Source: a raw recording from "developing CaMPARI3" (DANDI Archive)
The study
CaMPARI is a fluorescent calcium sensor that violet light converts permanently from green to red while calcium is high, marking active neurons. Its fluorescence also dims reversibly on binding calcium, opposite in sign to GCaMP. The authors expressed CaMPARI1 and candidate variants in mice with viral vectors and compared them.

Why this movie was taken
It is one of many recordings for comparing variants. Variant 13 was delivered by retro-orbital injection of a PHP.N-capsid virus. Two-photon imaging at 950 nm of visual cortex in living mouse phpV13-4 (P60), 140 µm deep by the recording's name, during visual stimulation whose type and timing are not stored. Left: fluorescence; active neurons would darken. Right: same area, with dimming below each pixel's 85th percentile in the clip, in noise units, shown white. 150 frames over 59.6 s, about 0.4 s apart, each averaging 12 raw frames (3087-4886 of 9640), smoothed in time and space. The view is a 172x172 px crop of a 512x512 field, enlarged twofold; crop and excerpt were placed using the authors' traces, not at random. Scale unknown; motion and bleaching are uncorrected. Mottle is noise; tissue movement, bleaching, stray light or vessel shadows can also show.

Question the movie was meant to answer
Does this variant's fluorescence change during visual stimulation and, if so, where and when?

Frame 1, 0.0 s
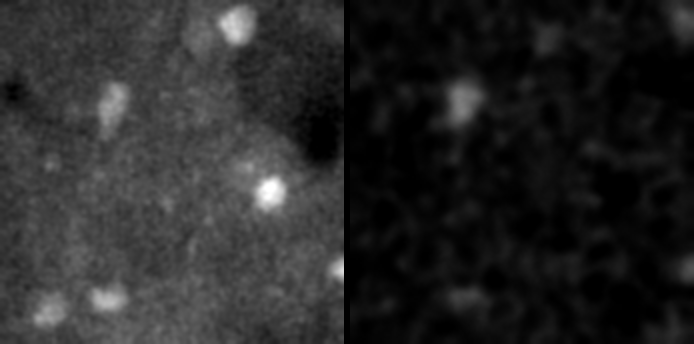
Neurons in the upper cortex of a living mouse, probably layer 2/3 at this depth, carry CaMPARI variant 13, delivered through the blood by a PHP.N-capsid virus. A handful of cell bodies stand out from dimmer neuropil, the mesh of axons and dendrites, so expression probably differs between cells. The dark zone beside the upper right cells is probably a blood vessel or its shadow, since plasma and blood cells carry no sensor.

When a visual neuron fires, voltage-gated channels admit calcium, which binds the sensor and lowers its fluorescence; pumps and exchangers then clear the calcium and brightness returns. The movie tests whether visual drive produces such reversible dips, and in which cells.

One neuron already seems to be in a high-calcium state: the elongated soma at upper left sits about 18% below its own upper brightness level, and the dimming signal matches its cell-body shape. The lower pair's right-hand cell, the cell at the right margin and a structure at the upper right corner show weaker dimming, roughly 11-15%, while the brightest soma shows none, so its calcium is probably near its own resting level. A static brightness map cannot rank activity, because it mixes expression with calcium. Recovery of the elongated cell would support a calcium transient over tissue drift.

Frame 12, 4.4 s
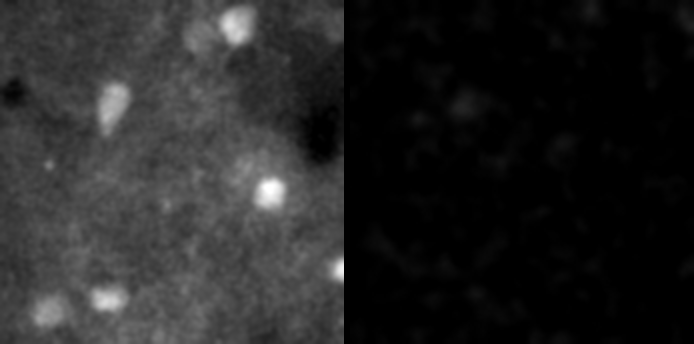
The elongated neuron is returning toward low calcium, as its sensor sheds calcium and regains fluorescence. Its dimming fills the whole soma, tapered end included, and holds at 18-19% through 1.6 s, falls to 13% by 2.4 s, then fades more slowly to about 8% at 4.4 s as the cell body brightens. Firing has probably slowed, leaving pumps and exchangers to clear calcium. The sensor may set much of this pace: purified CaMPARI1, on which the variant is built, releases calcium at 0.29 per second, a half-time near 2.4 s (PMC6202339), and this variant's own rate is not known.

The surrounding neuropil also loses its weak, diffuse dimming, from about 5% to 2%, between 1.2 and 2.4 s. That shared step could be a fall in population activity or a change in light. The elongated cell's dimming outlasts it by about two seconds, which favours a calcium signal of its own. The right-margin cell and the upper-right corner structure also recover more slowly than the field, and the lower pair's right-hand cell falls from 12% to 6% as the neuropil settles. These three start with more than twice the neuropil's dimming, so they were probably active too, though less securely.

Without stimulus timing, the neuron's transient cannot be tied to vision.

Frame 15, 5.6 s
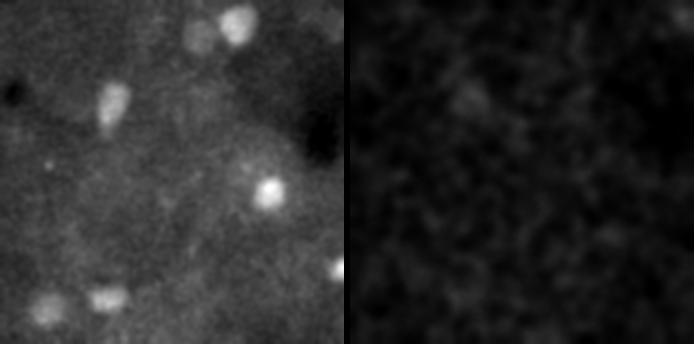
The cortex dims across almost the whole field, building from almost none at 4.8 s to about 6% in the neuropil at 5.6 s. A broad rise in calcium in axons and dendrites could do this, since visual input or a change in brain state can recruit neuropil widely. The cells do not move measurably as it builds, which makes a tissue shift an unlikely cause. The brightest soma and its bright upper-right neighbour lose only a few percent, whereas a general loss of light should dim them as much as the neuropil. Some light loss may still contribute, because the grey border of the vessel zone also dims slightly; the vessel's core is too dark here to show any change.

The lower pair's right-hand neuron dims a little faster than the field, from about 3% to 9%, and may be starting to gain calcium. The elongated neuron's dimming strengthens only along with its surroundings, by about four percentage points, so this is not convincing renewed firing.

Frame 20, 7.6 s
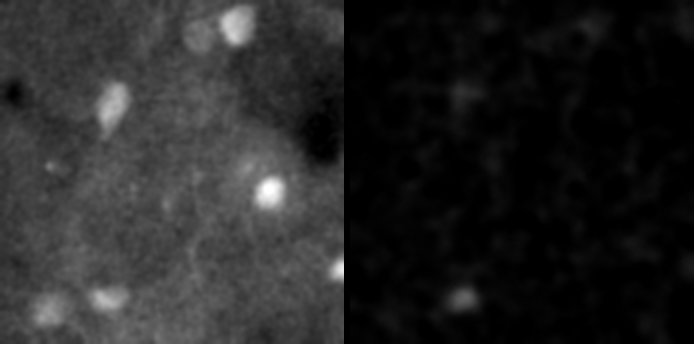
The right-hand neuron of the lower pair now shows the clearest candidate calcium rise since the elongated cell's. Its dimming reaches about 14% by 6.4 s and holds there through 7.2 s, while the neuropil's diffuse dimming peaks near 6.0 s and has more than halved by 7.6 s. This cell therefore departs from the shared signal, as expected if spikes opened its calcium channels and calcium-bound sensor accumulated in the soma. Its left-hand partner dims no more than about 5%, like the surrounding neuropil, so a general light change is unlikely.

Movement explains it poorly, because the cells stay in place through the dip. The right-margin cell and the upper-right corner structure dim by about 10-12% near 6.4 s, but ease sooner, so any calcium rise there is briefer.

The elongated neuron also reaches about 12% near 6 s, from a start of 7%, and fades with the field, so renewed firing there still looks unconvincing. A return of the lower cell's brightness would complete the case for calcium.

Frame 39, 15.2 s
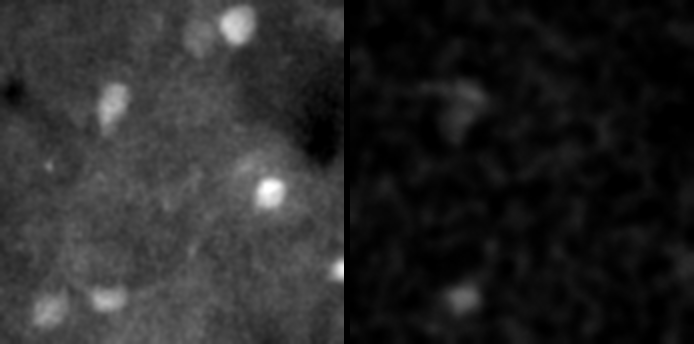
The lower pair's right-hand neuron completes one dimming cycle and begins another, the pattern expected if calcium rises, clears and rises again. Its sensor has regained more than half of its lost fluorescence by 8.8 s and shows no dip from 10.0 to 12.4 s. Dimming returns at about 13.2 s and strengthens to 14% by 15.2 s.

The neuropil is quiet around 11 s, dims diffusely from about 13.2 s to a low near 14.0 s, then begins to recover as the lower neuron keeps dimming. This repeats the order seen near 6 s: a weak shared dip, then a longer one in the same cell. Its onset comes about 8 s after the first. Recurring network drive, perhaps visual, could produce this; repeated body movement is less likely, since the cells hold their positions.

The elongated neuron is probably gaining some calcium again, since its dimming spreads through the soma to about 11%, twice that of the neuropil. A faint streak reaches beyond its upper edge and may be a neurite. The right-margin cell dims by a similar amount. The brightest soma still shows no clear dip.

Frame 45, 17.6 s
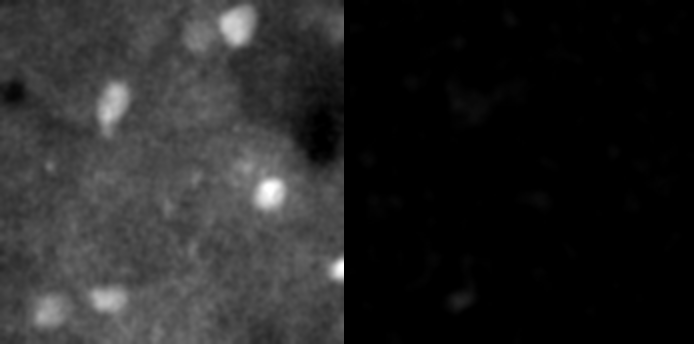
The lower pair's right-hand neuron completes its second dimming cycle, as expected if a burst of calcium entry ends and pumps and exchangers clear the load. Its dimming peaks at about 17% at 15.6-16.0 s, then falls steadily to about 6% at 17.6 s. The cycle lasts three to four seconds, a little longer than the first, though slow sensor unbinding and smoothing may help set that length.

The elongated neuron peaks slightly earlier, near 15.2 s, and recovers gradually: about half of its dimming is gone by 16.8 s and a weak residue remains at 17.6 s. The two cells therefore do not simply share one time course. The streak beyond its edge fades sooner, as a briefly active neurite might.

The neuropil's weak dimming also disappears by about 17 s, so part of both recoveries is shared with the field. The lower cell was still strengthening as its surroundings quieted, which best supports calcium of its own. Visual drive remains untested.

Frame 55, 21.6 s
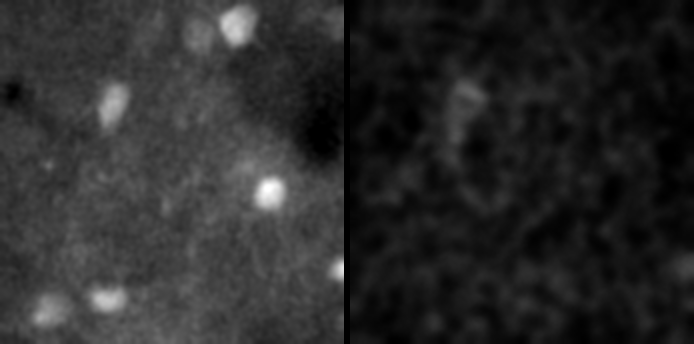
The network passes through a quiet spell, then dims together. From 18.4 to 20.4 s the elongated neuron stays at its upper brightness and the lower right-hand neuron close to it, as expected if calcium stays low and the sensor is mostly unbound. Diffuse dimming starts at about 20.8 s and covers nearly the whole field by 21.6 s, reaching about 7% in the neuropil.

The elongated neuron and the right-margin cell already exceed the field, at about 13% and 15%, so both are probably gaining calcium of their own. The elongated cell's dimming is strongest at the upper edge and tapered end, and a faint trail leads on past that end, possibly along a neurite. The cells do not shift, so movement is an unlikely source. The border of the vessel zone also dims by about 5%, so some shared loss of light remains possible.

Shared dips now begin near 5, 13 and 21 s, about 8 s apart, which suggests a rhythmic drive, possibly visual. The lower neuron dims no more than its surroundings this time; in the earlier two cycles, its dip outlasted the field's.

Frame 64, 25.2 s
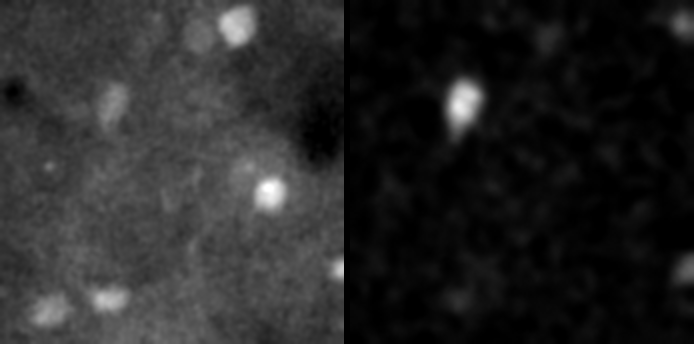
The elongated neuron goes through its strongest calcium rise so far, probably driven by sustained firing. Its dimming climbs steeply from 21.6 to 22.8 s, is strongest at 24.0-24.8 s, when the soma has lost nearly 30% of its brightness, and starts to ease at 25.2 s, about four seconds after the shared onset. The dip begins at the upper end but soon fills the whole cell body.

The neuropil's shared dimming lasts too, staying near 6% until 24.8 s and easing only then. It is longer than the earlier two, and it is much too small to account for the elongated cell's loss. Calcium in many axons and dendrites during the same drive fits.

The right-margin neuron dims by about 22% over the same period, a structure at the upper right corner follows more slowly to about 16%, and the faint upper soma reaches about 10%, so several cells are probably recruited together. The brightest soma stays within a few percent of its own level, which argues against a general light change. The lower right-hand neuron shows little beyond its surroundings, so its dip does not reliably follow the shared one.

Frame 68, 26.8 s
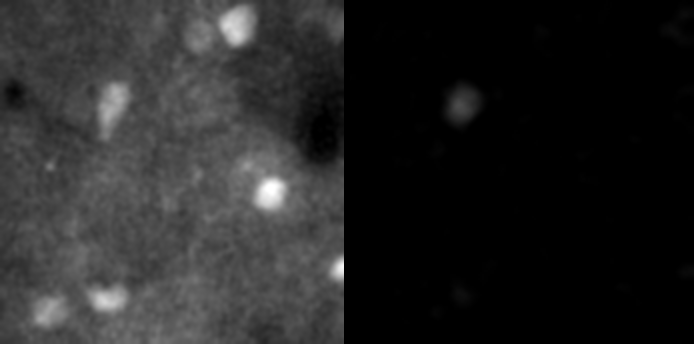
The elongated neuron's calcium load is clearing, as expected once firing slows and pumps and exchangers outpace calcium entry. Its dimming halves in about 1.6 s, from nearly 30% at 24.8 s to 15% at 26.4 s, and is still about 12% at 26.8 s, while the soma brightens again above the neuropil. That reversal supports sensor binding and release rather than bleaching, and the smooth decline may be paced as much by slow unbinding from the sensor as by clearance.

The tapered end recovers before the middle of the soma, where the last dimming remains. A thin process has more membrane per volume and should clear calcium faster, which is probably part of the reason. It also shares more of its signal with the surrounding neuropil, which recovers by 26.0 s.

The right-margin cell and the upper-right corner structure also recover, with only weak dimming left at 26.8 s, so the group returns toward rest together, with the most strongly dimmed cell finishing last. The brightest soma still shows no dip.

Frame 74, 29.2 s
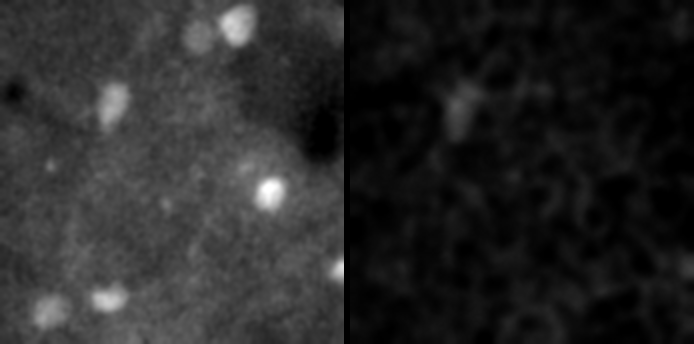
The cortex finishes one recovery and enters a fourth shared dip. The elongated neuron's sensor keeps shedding calcium, but its recovery stalls with about 8% of dimming left at 28.0-28.4 s, so it starts the next cycle with calcium, or calcium-bound sensor, still above rest. The neuropil meanwhile is fully quiet. Diffuse dimming then appears at 28.8 s and spreads by 29.2 s, and the elongated soma dims again from its upper edge to its tapered end, together with the right-margin cell.

This onset falls 8 s after the last one, as the earlier spacing predicted, so the rhythm looks more secure. A repeating visual stimulus could drive it. Slow vessel-diameter oscillations, known in cortex at roughly 0.1 Hz, could shade the tissue periodically, but they would rarely keep time to within a frame, as these onsets have. At 21.6 s a similar start preceded a strong calcium transient; whether the elongated cell outlasts its surroundings will again be the test.

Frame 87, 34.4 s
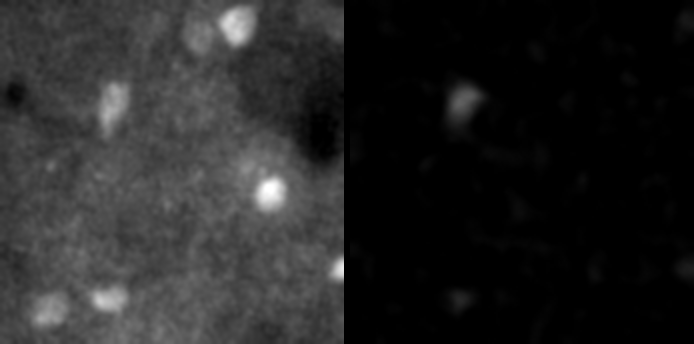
The elongated neuron goes through another large calcium transient, probably a second bout of sustained firing. Its dimming fills the soma and tapered end by 30.0 s, peaks at about 28% near 32.0 s as the cell body fades almost to neuropil brightness, then declines to about 14% at 34.4 s. The neuropil's dimming peaks near 7% at 29.6-30.0 s and declines slowly, still 5% at 32.0 s and gone by about 34 s, so the elongated cell strengthens while its surroundings recover and then outlasts them. It passes the test set at 29.2 s; vessel oscillation or focus alone explains this dip poorly. The tapered end again recovers first.

The right-margin cell, the upper-right corner structure and, more weakly, the faint upper soma rise and recover alongside it, repeating the group seen near 24 s. The lower right-hand neuron joins late, reaching about 12% at 32.0-32.8 s before fading, while the brightest soma stays bright.

This peak follows the last by about 8 s, yet the lower neuron dominated the first two cycles and the elongated one the latest two. Changing visual stimuli engaging differently tuned neurons could explain that switch, but this is a guess without stimulus timing.

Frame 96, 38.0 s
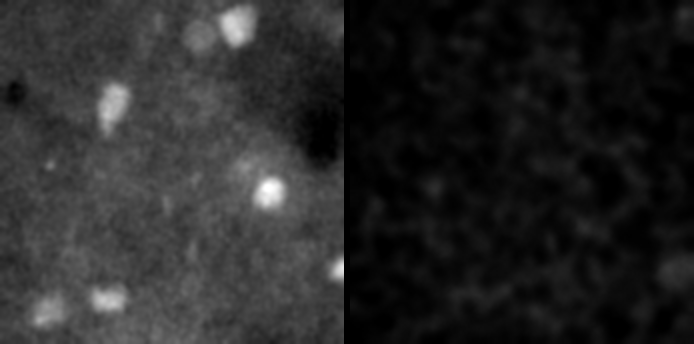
The active neurons finish clearing their calcium, the network falls quiet, and a fifth shared dip begins. The elongated neuron's dimming drops by 35.2 s, thins to almost nothing at 36.0 s and is gone by 36.8 s, with its soma bright again, so its sensor has probably returned to the mostly unbound state. The lower right-hand neuron recovers sooner, by about 35.2 s.

Diffuse dimming is absent at 36.8 s but spans the neuropil by 37.6 s, again 8 s after the last onset. The brightest soma loses no more than 1-2%, whereas a general light loss should dim bright cells too, so calcium in axons and dendrites fits better.

The elongated neuron dims by only about 5%, no more than the neuropil around it. The right-margin cell and upper-right corner structure dim by nearly 10%, and the lower right-hand neuron is beginning to exceed its surroundings. Unlike the previous two cycles, the elongated neuron has not joined at onset, so shared dips do not reliably recruit it.

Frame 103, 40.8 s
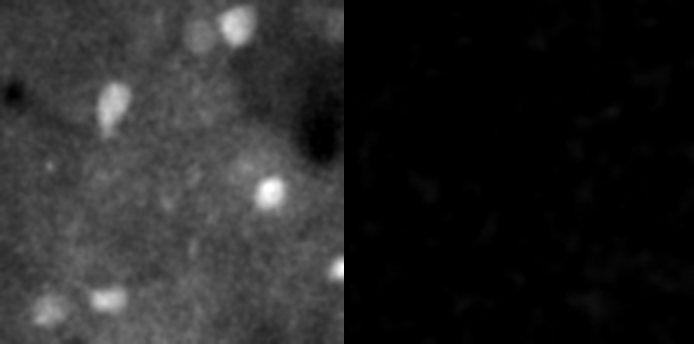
The network returns to rest after its fifth shared dip, which recruits a different and weaker set of neurons. The neuropil's diffuse dimming thins from 38.4 s and is nearly gone by 40.0 s. The right-margin cell outlasts it, still about 10% dim at 39.2 s and 8% at 40.0 s, before recovering by 40.8 s. A small calcium rise of its own is the likely reason.

The lower right-hand neuron also shows a modest dip, about 10% at 38.4 s and 8% at 39.2 s, again roughly twice the field's and slower to clear. It is probably a small calcium rise. The cells stay in place meanwhile, so a tissue shift is a poor explanation.

The elongated neuron dims no more than its surroundings and is back to full brightness by 40.8 s, so its calcium probably stayed near rest. If a repeating visual stimulus drives the rhythm, this presentation was probably ineffective for that cell, or its response varies from trial to trial.

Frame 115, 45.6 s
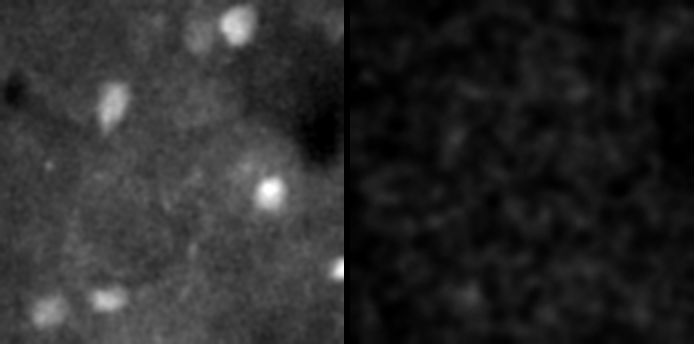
The network rests for about three seconds, then enters a sixth shared dip. From 41.6 to 44.0 s almost no dimming remains in neuropil or somata, so calcium is probably near its floor and most sensor unbound. This complete return to upper brightness so late in the clip, with the elongated soma slightly brighter than in any earlier rest, argues against substantial bleaching as the cause of the dips.

Weak dimming starts in the neuropil at about 44.8 s and reaches about 6% over most of the field by 45.6 s, again 8 s after the last onset. Rhythmic drive of axons and dendrites, perhaps visual, remains plausible. The brightest soma loses only about half as much, which argues against a uniform light loss, although the border of the vessel zone dims nearly as much as the neuropil, so some light loss may add to it.

The elongated neuron dims slightly more toward its tapered end, and the lower right-hand neuron reaches about 9%, a little beyond its surroundings. The cells do not shift, but neither is yet a convincing calcium transient.

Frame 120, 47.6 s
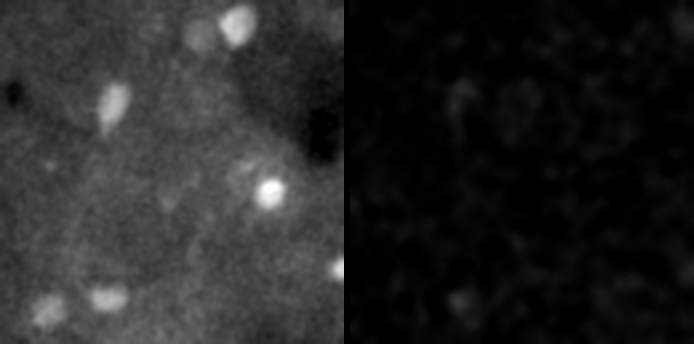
The lower pair's right-hand neuron goes through a modest dip, probably a small calcium rise from a brief bout of firing that its pumps and exchangers are now clearing. Its dimming spreads across the soma to about 12% by 46.0-46.4 s, then eases to about 9% at 47.2 s and slightly less at 47.6 s, while the neuropil recovers from 6% to 3%. The cell again outlasts its surroundings, as in the first two cycles.

The elongated neuron and the right-margin cell each dim by about 8-11% and hold there as the field recovers. The elongated cell's dimming lies along its upper edge and flank and is only a third as deep as near 24 s. No displacement of the cells accompanies it, so a small calcium rise is the more likely reading. The brightest soma returns to its upper level by 47.2 s.

The sixth shared dip therefore recruits the lower cell most clearly and the others weakly, so recruitment varies between cycles.

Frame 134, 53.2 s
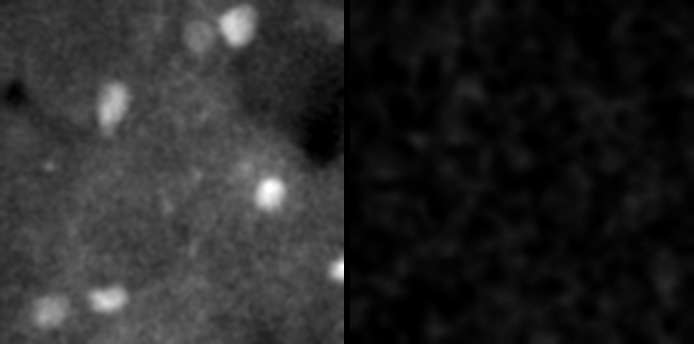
The network finishes its sixth cycle, rests, and then begins a seventh shared dip. The weak dimming of the elongated neuron, the right-margin cell and the lower right-hand neuron outlasts the neuropil's, still 5-11% at 48.8 s, and fades to almost nothing by 50.4 s, so calcium in all three has probably returned to resting level. Neuropil and somata then stay near their upper brightness until 52.4 s, among the most complete rests so far, which further argues against bleaching.

Diffuse dimming spans most of the neuropil by 53.2 s, 8 s after the last onset. The abrupt start, repeated to within about one 0.4 s frame over seven cycles, suits a clocked input such as a repeating visual stimulus far better than slow vessel oscillation, which tends to wander.

No neuron clearly leads: the elongated cell dims only slightly more than its surroundings, at its upper edge and tapered end, and whether it will fill the soma is not yet clear.

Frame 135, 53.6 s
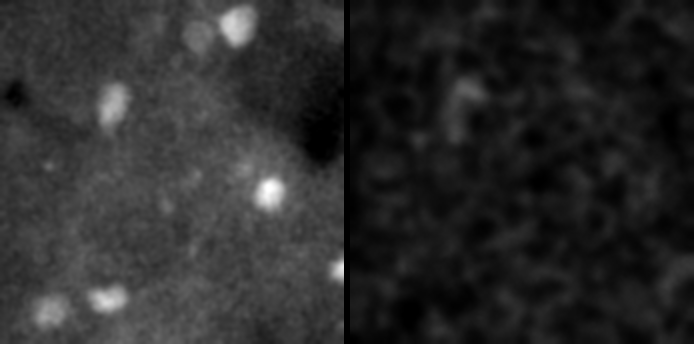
The seventh shared dip deepens over this single 0.4 s step, and the elongated neuron begins to stand out from its neuropil, probably as calcium starts to enter with renewed firing. Its dimming strengthens along the upper edge and down one flank to the tapered end, leaving the opposite side of the soma less affected; the cell body as a whole is about 12% dim, against 7% for the neuropil.

Calcium diffusing through the cytosol should soon fill the whole soma, so this one-sided hook may be an early stage. The cells have not moved, which makes a sideways or focal shift an unlikely source. The transient near 24 s likewise began at the upper end before filling the cell, whereas the edge dimming near 47 s never deepened. Spread through the soma, outlasting the neuropil, would confirm calcium.

The right-margin cell, which dimmed with the elongated one in its two large transients, has fallen by the same 12%, so the two are starting together again. The lower right-hand neuron and the brightest soma show no dip beyond the field.

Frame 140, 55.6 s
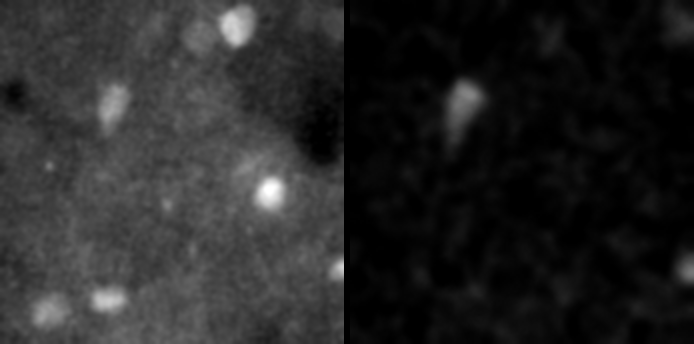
The elongated neuron goes through a third clear calcium transient, probably from renewed firing, and passes the test set at 53.6 s. Its one-sided hook of dimming fills the soma by about 54.4-54.8 s, then eases only slightly by 55.6 s, while the neuropil's shared dimming falls from 7% to about 4%. The cell body fades by about 18%, less than the nearly 30% near 24 and 32 s. Dimming stays strongest at the upper end and trails past the tapered one, perhaps along a neurite.

The right-margin cell dims alongside it by more than 20%, and the upper-right corner structure and faint upper soma more weakly, so the same group is recruited again. The brightest soma shows no clear dip, and the lower right-hand neuron does not exceed its neuropil.

This response comes four cycles after the one that began near 21.6 s, and the lower cell's dips near 14 and 46 s are similarly spaced. A repeating sequence of stimuli exciting differently tuned neurons could explain that, but this is a guess from few cycles.

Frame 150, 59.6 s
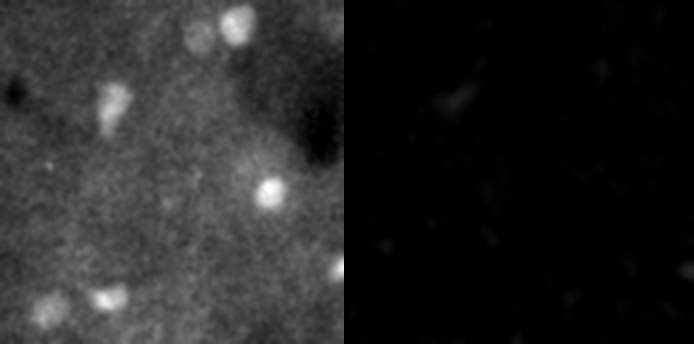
The elongated neuron completes its third large calcium transient seen from its start, as expected if sustained firing ends and clearance overtakes entry. Its dimming returns to a second, similar peak of about 19% near 56.8 s, is still strong at 57.6 s, then falls to 13% at 58.4 s and about 6% at 59.6 s as the soma brightens. The tapered end again recovers before the cell body. The right-margin cell peaks and starts to fall with it, so a common input probably ended for both, but it then stays about 10% dim to the end of the clip. The fall begins about four seconds after the shared onset, much as near 25 and 33 s.

The neuropil dims again briefly near 56.8 s and is quiet by 58.4 s. The lower right-hand neuron shows no dip of its own.

Extrapolating the 8 s rhythm back, the transient under way at the start falls four cycles before the one near 32 s. In earlier CaMPARI work, gratings drifting in eight directions were shown for 4 s with 4 or 8 s of gray between (PMC9871923). If a similar ordered series ran here, cycles four apart would carry opposite directions of one orientation, which orientation-tuned neurons often share. That is a guess. The variant therefore appears to report reversible, cell-specific activity, but stimulus timing is needed to call it visual.

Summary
Cortical neurons carry CaMPARI variant 13. Firing admits calcium, which binds the sensor and dims it; as calcium is cleared and leaves the sensor, brightness returns. The elongated neuron is 19% dim at the start and largely recovers by about 4.4 s. It dims weakly near 6, 15 and 47 s, and shows large, soma-filling transients of about 29%, 28% and 19% peaking near 24, 32 and 55-57 s, each recovering. The right-margin neuron dims with it in all three, by 20% or more, and an upper-right corner structure and the faint upper soma follow more weakly. The lower pair's right-hand neuron instead dims most near 7, 16 and 46 s (12-17%), with smaller dips near 32 and 38 s. The brightest soma shows no clear dip.

Seven field-wide dips of 5-7% in the neuropil begin near 5, 13, 21, 29, 37, 45 and 53 s. They last about two seconds in some cycles and about four in those with large transients, with quiet rests between. The cells do not shift measurably during them, and repeated returns to upper brightness argue against bleaching.

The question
Mostly yes. The variant's fluorescence changes reversibly, most securely in the elongated and right-margin neurons. The elongated soma is strongly dim around 24.0-24.8, 32.0 and 56.8 s, and back to full brightness at 36.8 s. It exceeds and outlasts the neuropil's dip while the brightest soma stays bright and nothing moves, so calcium is the best explanation. The lower right-hand neuron's dips near 7, 16 and 46 s are smaller but also outlast the field's.

The shared dips repeat every 8.0 s. Their steepest fall comes about 4 s into each 8 s stretch of the raw frame count, and in another recording from this mouse, at 120 µm, seven of eight falls come at the same point. That points to the recording's own clock, hence probably the visual stimulus, rather than vessel oscillation or movement. Earlier CaMPARI work used 4 s gratings with 4 or 8 s of gray (PMC9871923). Recordings of other variants follow this timing less consistently, and one of variant 10 brightens instead. The stimulus record is still needed to call any response visual, and the area was chosen using activity traces, so it cannot show how common responses are.

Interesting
1. The two neurons favour different cycles. The elongated cell dominates those beginning near 21, 29 and 53 s, the lower one those near 5, 13 and 45 s, and responses four cycles apart look alike in both. Eight grating directions in order would do this, because directions four steps apart share an orientation. Confidence is low to moderate, with barely two repeats. Aligning the full recording to stimulus logs, and shuffling direction order, would test it.

2. Neuropil dims at every onset, but only some somata dim further. In mouse visual cortex, neuropil responses to gratings are more reliable than those of nearby somata (PMC5519560). Blood may contribute, because gratings also dim calcium-insensitive GFP in this layer (PMC12119086); the 2-3% loss in the brightest somata may be a rough guide to that share. Confidence is moderate. A calcium-insensitive reference label would separate the two.

3. The brightest soma never clearly dips. It may be untuned to these inputs, silent, or altered by heavy expression, for instance through calcium buffering. Confidence in the absence is moderate, in any cause low. Broader stimuli, targeted electrical recording and comparing response with expression across many cells would separate these.

